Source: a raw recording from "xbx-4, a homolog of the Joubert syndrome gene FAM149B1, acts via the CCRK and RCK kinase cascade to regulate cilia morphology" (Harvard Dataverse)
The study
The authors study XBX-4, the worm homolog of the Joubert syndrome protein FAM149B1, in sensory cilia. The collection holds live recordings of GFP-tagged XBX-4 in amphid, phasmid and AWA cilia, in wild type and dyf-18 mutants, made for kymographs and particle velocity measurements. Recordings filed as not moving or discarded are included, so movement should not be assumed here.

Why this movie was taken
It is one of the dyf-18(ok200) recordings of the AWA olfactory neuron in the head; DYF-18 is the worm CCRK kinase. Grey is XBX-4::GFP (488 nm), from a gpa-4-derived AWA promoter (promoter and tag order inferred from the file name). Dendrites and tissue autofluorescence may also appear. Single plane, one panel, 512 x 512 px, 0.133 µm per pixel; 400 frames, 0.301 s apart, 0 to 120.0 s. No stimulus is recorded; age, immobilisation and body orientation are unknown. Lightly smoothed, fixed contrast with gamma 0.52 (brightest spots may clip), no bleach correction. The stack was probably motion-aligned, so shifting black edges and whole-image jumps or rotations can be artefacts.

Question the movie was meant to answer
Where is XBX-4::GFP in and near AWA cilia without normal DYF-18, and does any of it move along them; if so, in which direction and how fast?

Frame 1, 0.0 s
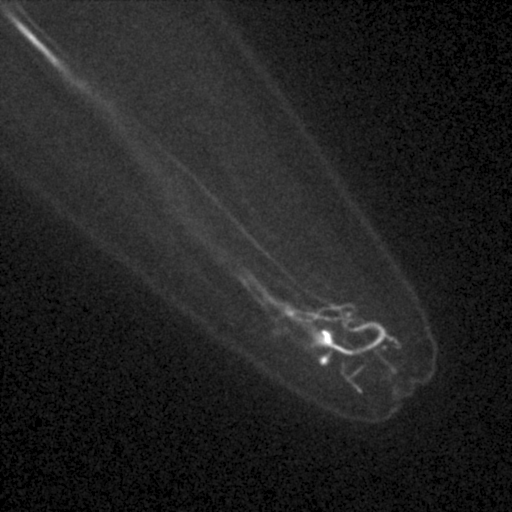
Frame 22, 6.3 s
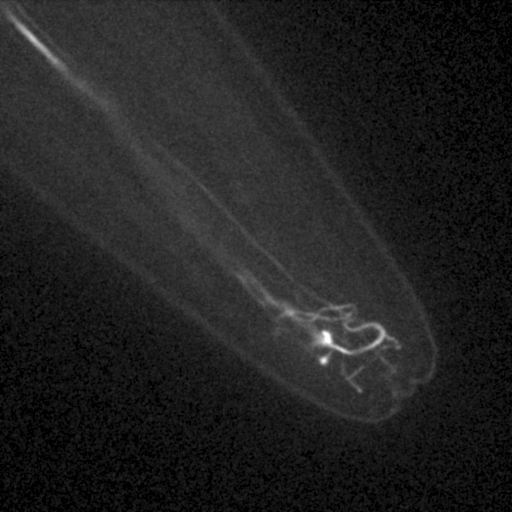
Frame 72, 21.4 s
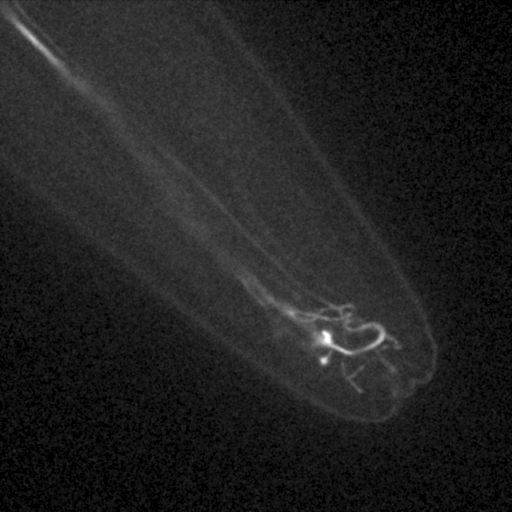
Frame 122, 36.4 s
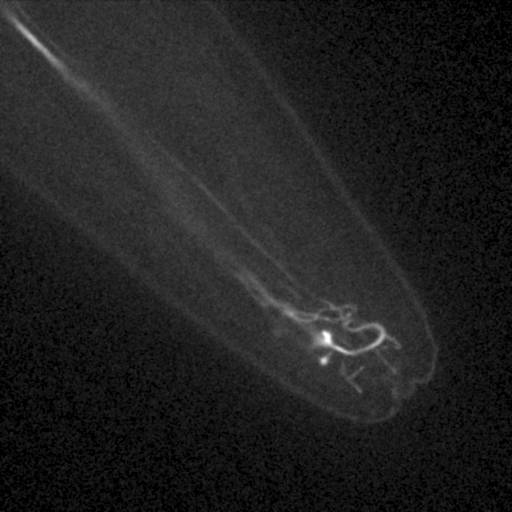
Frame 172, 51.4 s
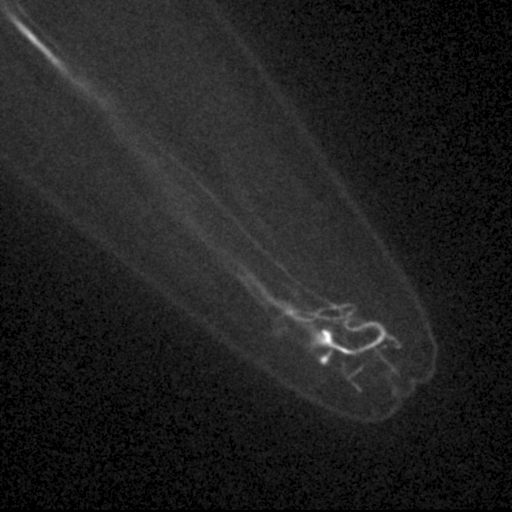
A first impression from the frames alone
XBX-4 shows three position-locked speed zones, with fast distal transport kept despite the loss of DYF-18. Frames (measurements in the notes): outward speed is about 0.35-0.45 µm/s over the first 4-5 µm, 0.55-0.6 µm/s up to about 8.5 µm and 1.05-1.3 µm/s beyond, and the pattern recurs for most of the two minutes. Known: in phasmid cilia kinesin-II hands trains to faster OSM-3, and the DYF-5/DYF-18 pathway influences kinesin distribution. Inference: a fast outer zone suggests that OSM-3-like transport can still be engaged in AWA without normal DYF-18. The mutation might instead lengthen the slow zone or shift the handover, which this movie alone cannot tell. Fixed zone borders could mark changes in axoneme structure or in the motor mix.

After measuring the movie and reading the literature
Ciliary cargo speeds up outward without DYF-18
In two of three measurable worm smell-neuron cilia lacking the kinase DYF-18, XBX-4 particles clearly speed up on the way out (about 0.4 to 1.1 micrometres per second in this movie), as known for cargo passed from a slow to a fast motor, but no motor was imaged and normal animals could not be measured well enough to compare.

Cilia are built by trains of cargo driven outward by motors. In other worm sensory cilia, slow kinesin-II gradually gives way to faster OSM-3 and trains speed up. Does XBX-4 in the AWA smell neuron do this without the kinase DYF-18?

Limits first. No motor was imaged, wild type gave no usable profile, the key test for three zones is a tie, and no calls remain for further tests.

In this movie XBX-4 clearly moves outward and speeds up: about 0.39 µm/s near the base, 0.5 at 4.7 µm, 0.7 at 6.7 µm, and 1.0-1.2 from 10.6 to 14 µm. These stretches exceed a scrambled control; 8-10 µm does not. The end speeds recur in 4 of 4 time blocks, and 13 of 15 traced streaks are faster outside than near the base, though only 7 rise steadily.

Three locked zones are neither shown nor excluded. Three steps fit with speeds near the reader's, but one smooth ramp fits equally well (difference 0.002 ± 0.003, six blocks). Only the reader's outer border near 8.5 µm is disfavoured by simulation. Published work says AWA cilia lack clearly demarcated segments.

Strong acceleration occurs in 2 of 3 measurable dyf-18 cilia. Movie 020 rises from 0.52 to about 1.6-1.8 µm/s, faster than the OSM-3 speed quoted and weakly supported between 2 and 5.3 µm. The main path of 012 stays at 0.69-0.85 over 13 µm, while an unidentified second path runs at about 1.2-1.4. Movie 044 gave nothing usable. Fast distal transport is therefore possible without DYF-18, in these cilia, but not uniform.

Wild type offers isolated points: one near 1.03 µm/s above the null but with a wide interval (053) and a borderline slow one (048). No change caused by dyf-18 can be claimed.

Could processing create it? The speed profile averages many trains, but a simulation of abrupt random switches looked different. Drift is under 0.2 pixel and focus jumps were excluded. The single-plane projection would need about 69 degrees of tilt to explain everything, unlikely given the sharp proximal outline, though smaller distortions remain possible.

Gradual kinesin-II to OSM-3 handover is the best explanation, 55-60%; crowding and axoneme differences are rivals. The nearest paper opened, PMC11043347, shows gradual acceleration in phasmid cilia. What may be new is only the instance: XBX-4, AWA, dyf-18. The deposit lists velocity measurements, but the paper could not be opened. Next: XBX-4 with KAP-1 and OSM-3 in 3D-traced cilia of both genotypes.

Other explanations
1. Projection (tilt in depth). Under 10% as main cause. For 1.1 to look like 0.39 the proximal piece needs about 69 degrees, i.e. 8 µm of depth over 3 projected µm (geometry); its width there is 0.48-0.53 µm. Depth of focus and 3D shape were not measured, and moderate tilt may distort the profile, notably where it blurs at 4 and 8-9 µm, and may explain part of the spread between movies.
2. Crowding or an extended transition zone slows trains, no change of motor. About 15-20%. PMC11043347 reports slow motion and acceleration within the first ~1 µm; here the slow part lasts about 3 µm, but a mutant AWA cilium could differ.
3. Change of axoneme structure or stability along the cilium. About 15%, compatible with handover. PMC9454703 notes more stable AWA microtubules without DYF-18. Nothing here marks the axoneme.
4. Three discrete zones with fixed borders. Not excluded: tied with a ramp, and the fitted speeds are near the reader's. Not shown either, and not repeated as three zones in another movie.
5. Noise, drift, alignment. Very unlikely in the main movie at 1.3-7.3 and 10.6-14.0 µm; not excluded at 8.0-10.0 µm.
6. dyf-18 lengthens the slow zone or shifts handover. Cannot be tested; wild type gives only the isolated points listed above.

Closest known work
All papers below were opened as passages around search words, not read in full.
Nearest: PMC11043347 (opened): C. elegans phasmid cilia; slow kinesin-II gradually replaced by faster OSM-3, 'more gradual acceleration' in the handover zone. Same: slow-to-fast profile. Differs: neuron; wild type, TZ and kinesin mutants; not XBX-4 or dyf-18.
PMC9454703 (opened): review; handover zone, gradual velocity increase, ~0.5 and ~1.3 µm/s; more stable AWA microtubules without DYF-18; cites Yi 2018 on CCRK/MAK and kinesin-2 motility (original searched for, not found).
PMC11593760 (opened): AWA IFT seen with OSM-6 in the primary stalk, very rarely in branches; abolished when kap-1 and osm-3 are both inactive. No speed profile or dyf-18 in the passages read.
PMC9391949 (opened): dyf-18(ok200) AWA morphology; AWA cilia 'lack clearly demarcated middle and distal ciliary segments'. No velocities in the passages read.
PMC11217292 (opened): handover stated for chemosensory cilia; no AWA speeds in passages read.
PMC13126320, PMC12237634, PMC6624019: opened, background. PMC12086565 (Mul 2025) and PMC8692433: not available. PMC3555962: not opened, search text only.
Left as new: a position-resolved speed rise for XBX-4 in AWA without DYF-18, seen strongly in 2 of 3 measurable cilia, unless the unread source paper or Yi 2018 reports it.

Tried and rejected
First speed estimators favoured 1.75 µm/s and similar interpolation lattice values or ran to the range limit; replaced by one with temporal smoothing and 4x upsampling. The replacement recovers simulated constant, ramp and step motion, but the 1.79 it gives in 020 is close to the old lattice value, so only 'about 1.6-1.8' is claimed; 020 also gives 2.04-2.37 at 18-18.6 µm and 1.44 at 20 µm near its path end. Single-streak tracing not used for borders (8 of 15 not monotone). Wild type tried along five paths and narrower windows: stem pixels approach the clipping level, and the narrower windows had no matching null; this is not evidence of absent transport. The upper path of 044 was never put through the estimator. My earlier draft wrongly said the signal fails the null only at 8-9.3 µm, omitted the second 012 path, understated the one wild-type 053 point, and said three zones were ruled out; all corrected.

